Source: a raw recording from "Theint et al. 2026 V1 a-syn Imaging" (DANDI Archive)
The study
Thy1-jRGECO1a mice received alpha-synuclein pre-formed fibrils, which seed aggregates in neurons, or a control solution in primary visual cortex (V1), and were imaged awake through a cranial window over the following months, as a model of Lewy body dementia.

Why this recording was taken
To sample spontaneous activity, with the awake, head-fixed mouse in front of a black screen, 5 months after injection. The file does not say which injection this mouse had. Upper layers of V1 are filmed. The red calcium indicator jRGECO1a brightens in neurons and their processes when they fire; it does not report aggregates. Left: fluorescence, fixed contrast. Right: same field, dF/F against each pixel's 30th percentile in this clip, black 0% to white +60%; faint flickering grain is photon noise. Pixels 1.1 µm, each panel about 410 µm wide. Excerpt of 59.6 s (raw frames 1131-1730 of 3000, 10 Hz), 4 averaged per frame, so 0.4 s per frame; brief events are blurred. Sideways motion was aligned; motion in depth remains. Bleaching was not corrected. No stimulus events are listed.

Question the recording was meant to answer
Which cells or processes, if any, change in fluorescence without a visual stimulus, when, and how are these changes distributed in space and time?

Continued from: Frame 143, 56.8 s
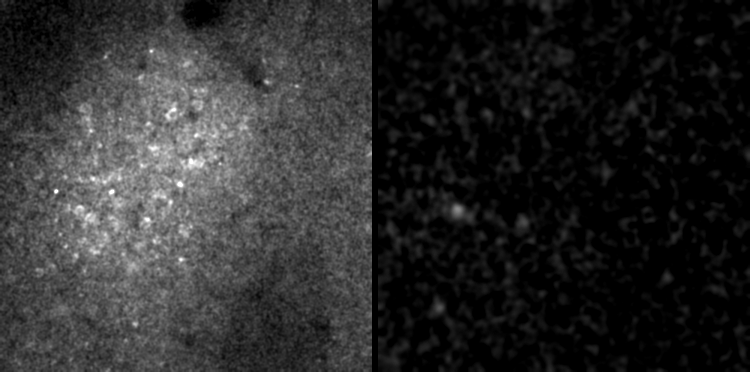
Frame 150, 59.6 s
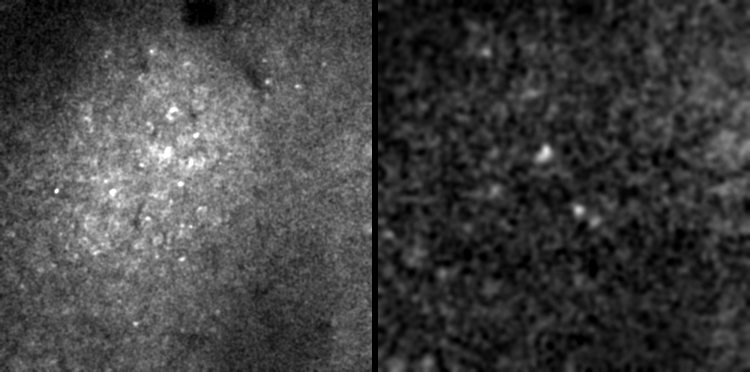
The network stays mostly quiet, with single cells firing, until a field-wide rise over the last 0.8 s. The cell that was declining at 56.8 s is near noise by 57.2 s, completing a stepped decay over about 0.8 s that supports a short burst. The faint spot below the patch brightens at 57.2 s and is lost by 57.6 s.

The ring-shaped soma in the lower patch, which also fired at 52.8 s, is weakly raised at 58.4 s, peaks at 58.8 s, dims by 59.2 s and is lost by 59.6 s. Its gradual rise and fall begins and peaks in quiet neuropil, which makes independent firing likely. One cell has thus been active at 16.4, 31.2, 52.8 and 58.8 s.

Neuropil starts to rise at 59.2 s and by 59.6 s is up by about 10% everywhere, most at the right. One element in the patch's centre and a pair to its lower right brighten sharply; the brighter of the pair is the neuron that fired at 39.6 s. Shared input may have recruited them, but the fine structure changes more than usual and signal along the right edge is uneven, so movement of the brain probably contributes. The excerpt ends before decay can decide.

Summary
In upper V1, pyramidal neurons integrate recurrent, thalamic and arousal-related input, and jRGECO1a brightens as spikes let calcium in. Here the network was mostly quiet, with sparse, brief firing by a small set of cells, several of which returned. The best-supported firing faded in steps at a fixed site: a neuron on the bright patch's right side (0.4-1.6 s, again 40.8-41.6 s), one lower left (1.6-2.4 and 56.4-56.8 s), two neighbours about 14 µm apart at the upper left edge (one at 21.6-22.0 and 48.0-48.8 s, the other at 24.8-25.6 and 40.8-42.0 s), one lower right (39.6-40.4 s) and a ring-shaped soma in the lower patch (52.8-53.2 and 58.4-59.2 s).

Activity at 16.4 s (two cells 150 µm apart) and 31.2 s was lost within 0.4 s. That fits the fast decay of Thy1-jRGECO1a, which halves in about 110-180 ms (PMC6181368), so brief firing is likely there too. Neuropil rose and fell repeatedly by up to about 10%, often within 0.4 s. Fine structure mostly stayed the same through these steps; signs of movement were clearest at 39.6 and 59.6 s. Several elements brightened at 59.6 s, but the excerpt ended before any decay.

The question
This movie answers it largely for cells and partly for neuropil. Without a visual stimulus, soma-sized elements in and around the bright patch brightened for about 0.4-1.2 s, singly or two to several at a time, and the membership changed from event to event. Neuropil rose diffusely, sometimes unevenly (2.4, 8.8, 33.2 s), with lows between (42.8, 54.0 s). Lit elements were more numerous when neuropil was high (correlation about 0.5, beyond what time-shifted data give). The isolated puncta did not brighten in proportion, so a change in laser power is unlikely, and shared activity is the likelier source. In other work V1 neuropil fluctuations are coherent over at least 200 µm (PMC5519560). Uncorrected movement could still contribute, and the recording does not report the input or the animal's behaviour. With unknown injection and no aggregate signal, nothing here bears on pathology.

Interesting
1. Two elements about 14 µm apart at the patch's upper left edge are active at different times: the upper, ring-shaped one at 21.6 and 48.4 s, the lower one at 25.2, 41.2 and 44.0 s. They are probably neighbouring cells, or a soma and another cell's process, with separate drive. Confidence that the sites are distinct is high, their identity low. A depth stack and all 3000 frames would test this.

2. Somata and neuropil seem only loosely coupled: cells joined diffuse rises (48.4, 52.8 s), but some fired in quiet tissue (44.0, 58.8 s), and neuropil rose without strong cells (18.0, 32.0 s). Unlabelled or out-of-plane neurons could supply the difference. Confidence is moderate; fast volumetric imaging with a calcium-insensitive reference and pupil or running records would help.

3. Several compact puncta stay bright in place from 0.0 to 59.6 s with little dF/F change. They may be axonal swellings or indicator in lysosomes, since jRGECO1a puncta elsewhere colocalise with LAMP-1 and respond less than the soma around them (PMC4846379), and lysosomal accumulation occurs in Thy1 lines too (PMC6181368). Persistence is clear, identity a guess. LAMP1, axonal and phospho-synuclein staining of the same field could distinguish these from pathology.

